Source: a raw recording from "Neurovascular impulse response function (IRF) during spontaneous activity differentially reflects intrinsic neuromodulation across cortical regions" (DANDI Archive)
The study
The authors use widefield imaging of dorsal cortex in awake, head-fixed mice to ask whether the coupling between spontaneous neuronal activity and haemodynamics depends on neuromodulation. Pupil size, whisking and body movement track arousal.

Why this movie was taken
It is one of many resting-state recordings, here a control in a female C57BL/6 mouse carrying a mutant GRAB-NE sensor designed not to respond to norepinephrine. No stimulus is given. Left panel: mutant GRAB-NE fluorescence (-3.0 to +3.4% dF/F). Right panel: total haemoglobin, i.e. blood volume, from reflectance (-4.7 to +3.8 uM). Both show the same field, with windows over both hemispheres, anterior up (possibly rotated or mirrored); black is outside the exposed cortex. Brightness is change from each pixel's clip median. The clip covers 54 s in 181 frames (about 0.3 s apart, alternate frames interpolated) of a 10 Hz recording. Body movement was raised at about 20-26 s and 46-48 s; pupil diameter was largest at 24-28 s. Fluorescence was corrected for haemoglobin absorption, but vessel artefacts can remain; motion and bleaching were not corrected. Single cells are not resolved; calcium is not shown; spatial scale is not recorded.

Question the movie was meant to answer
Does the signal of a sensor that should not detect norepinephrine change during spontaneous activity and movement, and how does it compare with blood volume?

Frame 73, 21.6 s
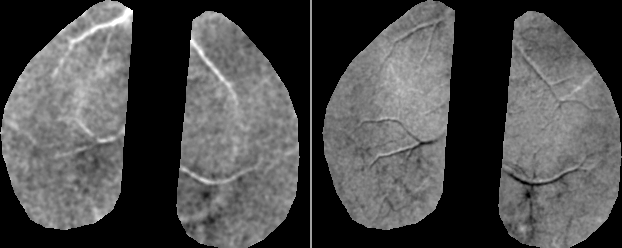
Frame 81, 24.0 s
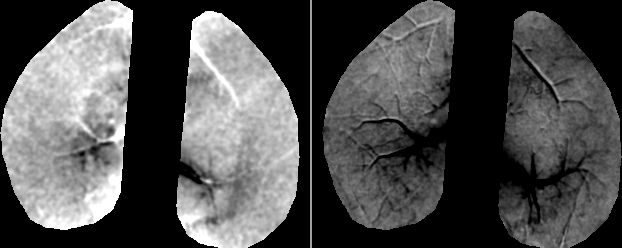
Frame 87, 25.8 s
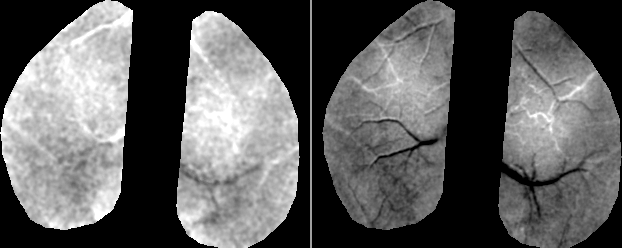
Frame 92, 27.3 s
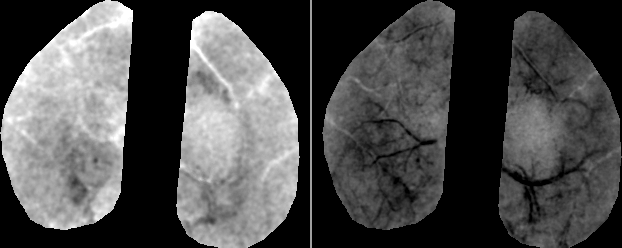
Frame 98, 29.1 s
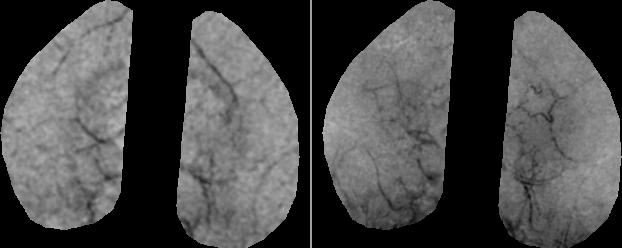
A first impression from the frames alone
Norepinephrine-blind sensor shows a seconds-long cortex-wide rise and fall with pupil dilation that blood volume does not explain. Seen: the background steps up from about 22 s, stays high from 24.0 to 27.6 s and returns near baseline by about 29 s. Blood volume is low at 24.0 s but high-contrast and recovering at 25.8 s, while the elevation persists. A larger blood loss near 51.6 s brings no comparable rise, and the second movement, without pupil dilation, brings only a small one. The earlier summary reports smoothed signal-pupil correlations of about 0.84-0.87 in this and two other mutant clips, similar to a working sensor. Inference: its time course is what one would accept as norepinephrine release and clearance, yet it must arise otherwise. Flavin autofluorescence from neuronal activation, a deoxyhaemoglobin or scattering change, pH effects on the fluorophore, focus change, or stray light linked to eye or face are all open.

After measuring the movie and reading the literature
Norepinephrine-blind sensor brightens in some movement and arousal episodes
In a mouse whose fluorescent sensor was altered so that it should not detect norepinephrine, the whole cortex still brightened by about 1.6% for several seconds around movement and pupil widening, and rises of at least 0.8% followed 6 of 16 movement bouts in three such mice; total blood volume did not account for it, and its cause is not known.

What could not be tested comes first: oxy- and deoxyhaemoglobin, raw frames, focus, non-brain pixels and fluorophore controls are absent, so the cause of this signal is open.

A sensor meant to be blind to norepinephrine should stay flat when a mouse becomes aroused. Here it does not. Across both hemispheres it ramps from 0.3% at 22 s to 1.8% at 25.8 s and is at baseline by 29.4 s. It exceeds the quiet windows on either side by 1.62%, in 99% of pixels. One detail of the first reading is wrong: the blood loss at 51.6 s is slightly smaller than the one inside the event, though it brings almost no rise. Dropping interpolated frames changes nothing; subtracting each pixel's median only sets zero, so neither projection nor excerpting made the event. The 0.6 s sampling may add aliased heartbeat noise. The authors' haemoglobin correction, applied before we see the maps, could have contributed.

Total blood volume does not account for it: several ways of removing it leave the pupil relation intact, although the lagged test has no positive control.

Counted over four mutant clips from three mice, 14 of 16 movement bouts gave a positive change, 10 exceeded the largest of 19 quiet windows, and only 6 reached 0.8%. Pupil correlates in three clips (0.83-0.86) and fails in the fourth (0.20), where the pupil hardly changes but two rises of about 1% follow movement. Neither movement nor pupil alone suffices; decaying movement tracks all four clips (0.68-0.80, beyond all shifted controls). In this clip one dilation carries much of the pupil correlation (0.55 without it).

The most likely source, about 60%, is residual optical correction mixed with brain shift or defocus. Two vessel-displacement terms beat every shifted control in three of four mutant clips and in neither working-sensor clip. Against this, pupil still predicts the signal after removing them (partial r about 0.74), the rise is larger away from vessels, and many vigorous bouts give little. Flavin fluorescence (15%) and residual ligand sensitivity (10%) remain.

The source paper could not be opened and may plot this control. The nearest print result is that GFP gives widefield movement responses like GRAB-NE's (PMC12119086). What is left as new is modest: an example with the mutant receptor that persists in haemoglobin-corrected maps. The practical inference, for these three mice and this set-up, is that a 1-2% rise is not by itself proof of norepinephrine release.

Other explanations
1. Flavoprotein autofluorescence from cortical activation, about 15%. For: parenchymal, seconds-long, sensor and HbT event maps agree in two clips (r 0.69, 0.56) but not clearly in the others (0.14, 0.27). Flavin signals survive haemoglobin correction in awake mice (PMC5759369). Against: responses greatly attenuated or absent without expressed fluorophore (PMC12119086). Test needed: wild-type mice; not available.
2. Residual NE sensitivity or another ligand, about 10%. For: pupil r in the two working-sensor clips is no higher (0.78, 0.70); some vigorous bouts without pupil dilation gave nothing. Against: designed not to respond; high-low pupil contrast smaller in the three pupil-following mutant clips (1.03-1.34 against 1.66-2.13%), though mice and expression differ. Test needed: dose response or receptor block in mutant mice.
3. Stray or varying light, about 6%. For: nearly cortex-wide. Against: regional structure (spatial SD 0.48%); related system shields illumination (PMC11177117). Non-brain pixels are masked: untestable.
4. pH effect on fluorophore, about 4%: PMC12119086 judges small pH changes negligible for GFP. Untestable here.
5. Total blood volume, about 5%. Against: held-out HbT kernel r 0.19 in this clip (-0.30, 0.15, 0.42 in others), residual pupil r 0.85. The kernel also fails in working-sensor clips, so it has no positive control. Oxygenation remains open.
6. Noise, bleaching, display scaling, frame interpolation: excluded for this event by return to baseline, window scan and non-interpolated frames.

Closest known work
Nearest: PMC12119086 (opened). Same: GFP, blind to ligand, gives about 1% changes at locomotion in two-photon imaging and strong widefield responses; widefield GRAB-NE1m responses were similar to GFP. Differs: GFP rather than mutant receptor, locomotion onset rather than pupil and body movement, attributed to haemodynamic occlusion; I did not verify whether widefield traces were haemoglobin-corrected. Left as new: a mutant GRAB-NE example that persists in haemoglobin-corrected maps and is not predicted by total blood volume.
PMC13251989 (opened): GFP and 405 nm controls lacked twitch- and whisk-aligned signals in fibre ACh imaging, but sensory stimuli gave later non-specific changes; partly contrary.
PMC10238096 (opened): mCherry axons did not respond to movement under two-photon; contrary at another scale.
PMC11177117 (opened): related widefield system with reflectance correction and shielding; no mutant passage returned.
PMC5759369 (opened): corrected flavoprotein signals in awake mice, sensory.
PMC9352348 (opened): GRAB-NE coupled to pupil during runs; no mutant sensor control in passages returned.

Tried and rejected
- First displacement fit (R2 0.94-0.99 with six terms): rejected as an edge artefact of unnormalised smoothing. Redone: six terms R2 0.62-0.63 in the four mutants, above the 95% level of independently shifted terms (0.39-0.58), but also 0.74 in one working-sensor clip.
- HbT by local coefficient, lags and held-out kernel: fails to remove the pupil relation; kernel lacks a positive control.
- Pupil as unique driver: not upheld. Filtered movement and whisking give R2 0.55-0.71 in mutants; adding pupil gives 0.63-0.86.
- Movement as sufficient driver: not upheld. Only 6 of 16 bouts reached 0.8%.
- Mutant-to-working amplitude ratio: different mice, strains and expression; smoothed peaks overlap (1.35-1.65 against 1.37-1.80%). Not used as a fraction.
- Injection test for displacement: an x shift moved the x term by 4.8-6.0 SD in mutants, 1.8 in one working-sensor clip; no y shift was injected.
- Frames every 0.6 s can alias heartbeat and breathing; behaviour is known only in 2 s bins.

